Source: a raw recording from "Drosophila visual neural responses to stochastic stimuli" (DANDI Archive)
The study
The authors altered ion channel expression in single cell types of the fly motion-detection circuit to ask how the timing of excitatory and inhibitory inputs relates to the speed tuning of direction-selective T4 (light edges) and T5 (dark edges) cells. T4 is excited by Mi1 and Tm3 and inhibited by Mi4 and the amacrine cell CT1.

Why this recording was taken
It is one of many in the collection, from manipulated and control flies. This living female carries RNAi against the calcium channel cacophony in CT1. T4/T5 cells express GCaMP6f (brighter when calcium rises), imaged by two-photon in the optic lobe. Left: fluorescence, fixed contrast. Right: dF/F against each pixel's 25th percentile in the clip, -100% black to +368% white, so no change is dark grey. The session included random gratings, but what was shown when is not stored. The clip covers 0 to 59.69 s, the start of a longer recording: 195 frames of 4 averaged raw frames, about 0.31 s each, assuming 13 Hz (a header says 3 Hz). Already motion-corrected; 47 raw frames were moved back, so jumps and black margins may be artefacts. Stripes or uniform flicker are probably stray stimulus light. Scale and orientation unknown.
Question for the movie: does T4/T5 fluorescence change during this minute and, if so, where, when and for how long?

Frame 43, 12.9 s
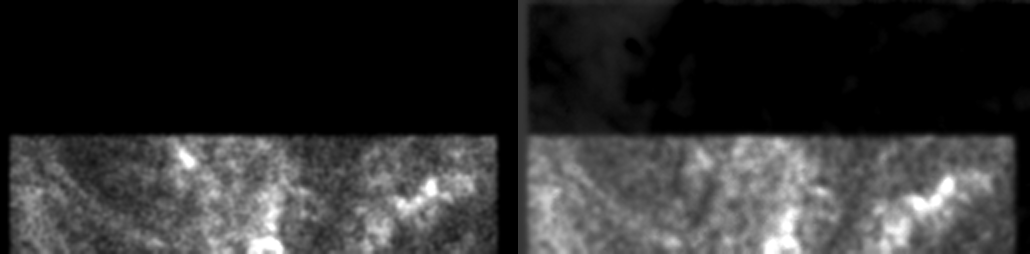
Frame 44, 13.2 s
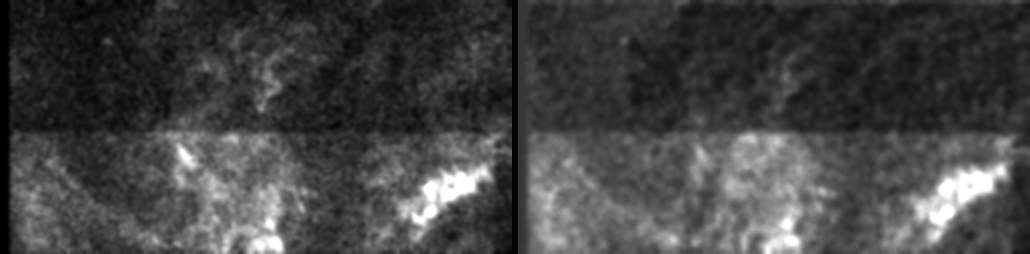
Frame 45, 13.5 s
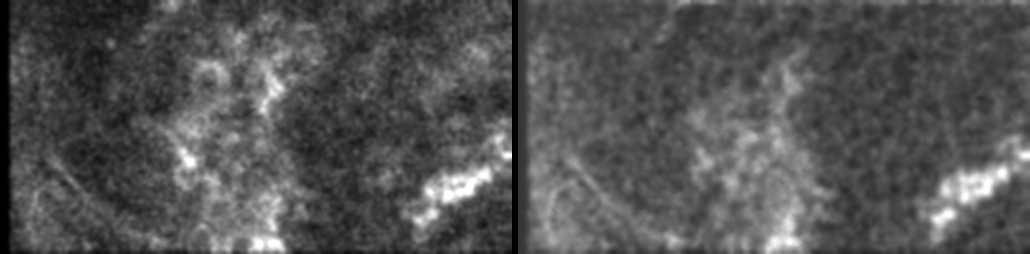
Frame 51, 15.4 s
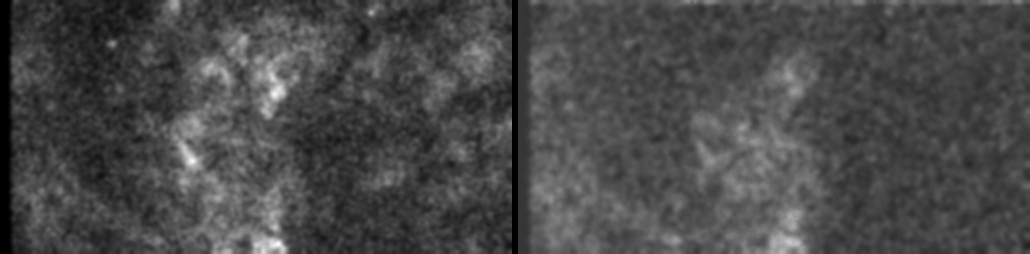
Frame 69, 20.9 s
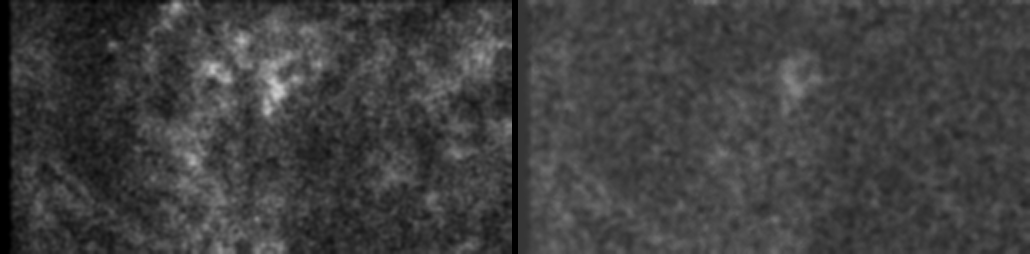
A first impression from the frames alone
Outward and inward waves light different, parallel rows of T4/T5 terminals. In the outward wave one beaded band fires bead after bead, strongest at 13.2 s. In the inward wave two rows separated by a dark gap flare at 32.6-32.9 s, and the brighter upper row was not lit at 13 s (frame-by-frame notes; the contact sheets show only the outward band). Lobula plate layers are known to receive T4/T5 subtypes with different preferred directions, so this is probably direction opponency seen as two adjacent layers in one plane. The lower row also flares weakly in the inward wave. That is unexplained: it could be incomplete direction selectivity, which is of interest when CT1 inhibition is targeted, or out-of-focus light.

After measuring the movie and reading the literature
Neighbouring fly motion layers prefer opposite directions
In this fly's visual centre, two side-by-side rows of motion-sensing nerve endings respond most strongly to waves travelling in opposite directions; the same pattern appears in all six flies examined and is already known for this brain region.

T4 and T5 terminals fill the lobula plate in layers, each tuned to one direction, so neighbouring layers should light up for opposite movements. Did two beaded rows in this CT1 knockdown fly do so, or did damaged frames, focus or blur create it?

What could not be tested comes first: no stimulus log, layer marker or z-stack exists here, so layer identity and moving edges are inferred. One measurement goes against the reading. In this fly's second wave pair the lower row did not prefer outward motion, 0 of 9 columns, being nearly silent to it.

In the first pair the rows differ clearly. An outward wave drives the lower row to 2.64 dF/F and the upper to at most 0.53; the inward wave drives the upper to 1.67-1.79 and the lower to 1.16. Damaged frames do not explain this: frame 45 is whole, shows 2.18 against 0.20-0.28, and still contains the upper row's resting texture, r=0.82 against 0.80-0.90 in quiet frames. Averaging four raw frames smears a moving wave along a row, but cannot place opposite waves in rows about 50 px apart. Excerpting matters more: one minute gives each wave once. The single plane leaves mixed depths possible.

Five other flies carry the interpretation. Waves arrive at nearly the same times in all six, and 6 of 6 show two adjacent bands of opposite preference. Rows chosen from waves 1 and 3, then tested on waves 2 and 4, keep their sign in 11 of 12 cases, the exception being the main lower row. Preferred waves sweep in order, rho 1.00 outward and -0.99 to -1.00 inward, in 6 of 6 flies. Weaker waves are less orderly: in rec_15982835 rho falls to 0.38 and -0.15, and in rec_15982768 whole-image agreement is only 57%.

The lower row's inward response is 0.44 of its preferred peak. A dark gap and its own fine pattern argue against simple blur. Incomplete selectivity is likely but untested. Knockdown flies average 0.32, 0.26, 0.32 null/preferred, controls 0.20, 0.33, -0.01, p=0.4; so few flies can neither show nor exclude a CT1 effect.

The nearest opened paper, PMC8769539, mapped opposed adjacent layers with ON and OFF edges; PMC5582866 states the layer rule. The source paper could not be opened. Nothing is new in principle.

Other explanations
1. Depth shift or wrong repair of shifted frames: about 2%. For: frames 41-44 are damaged. Against: upper row's texture is in plane at frame 45 (r=0.82), and four of the other flies have no such repaired frames.
2. Rows are different neuropils or T4/T5 compartments split by contrast: about 6%. For: the main lower row is nearly silent in wave 2. Against: in the other five flies both rows keep their direction sign in both pairs.
3. Lower row's inward flare is light from the upper row: about 10% as main cause. Against: dark gap and its own fine pattern, r=0.68 against at most 0.30. Light from other depths of the same layer is not excluded.
4. CT1-cac RNAi raises the non-preferred response: about 8% that it contributes detectably. Per-fly mean null/preferred 0.32, 0.26, 0.32 in RNAi, 0.20, 0.33, -0.01 in controls; exact permutation p=0.4, n=3 v 3. With three a side the smallest possible p is 0.1, so this cannot exclude an effect.

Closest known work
Nearest: PMC8769539 (passages read). GCaMP6f in T4/T5 lobula plate terminals with moving ON and OFF edges; layers A and B tuned on average front-to-back and back-to-front, adjacent layers with opposite tuning, preferred- and null-direction responses combined in a selectivity index. Same: indicator, cells, opposed adjacent layers. Differs: no CT1 knockdown, logged stimuli. Left as new: nothing in principle; only that the arrangement is also visible in three CT1-cac RNAi flies.
PMC5047565 (passages read): gratings in four directions activate specific sublayers of T4/T5 terminals, 'as previously reported'. Differs: GCaMP5, gratings.
PMC5582866 (passages read): layers 1-4 prefer front-to-back, back-to-front, up, down (citing Maisak 2013), shared by T4 and T5.
PMC13211874 (passages read): C2 block raises null-direction response; names CT1 as a suggested null-suppression source. No CT1 test seen in the passages.
PMC8371135 (passages read): CT1 as T5 input; no layer map seen in the passages.

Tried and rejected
Frame-repair error, depth shift and blur as causes. A knockdown-specific loss of selectivity: not distinguishable. Per-pixel maximum ratios are inflated by noise, so column means with quiet windows were used; one control (rec_15982269) has quiet-window peaks up to 0.47, so its ratios are poor. Whole-image correlation between wave pairs includes neighbouring tissue and is weaker than the row test. First bead match searched only 5 px; repeated with 12 px, same optimum. Main lower row's silence in wave 2: unexplained.

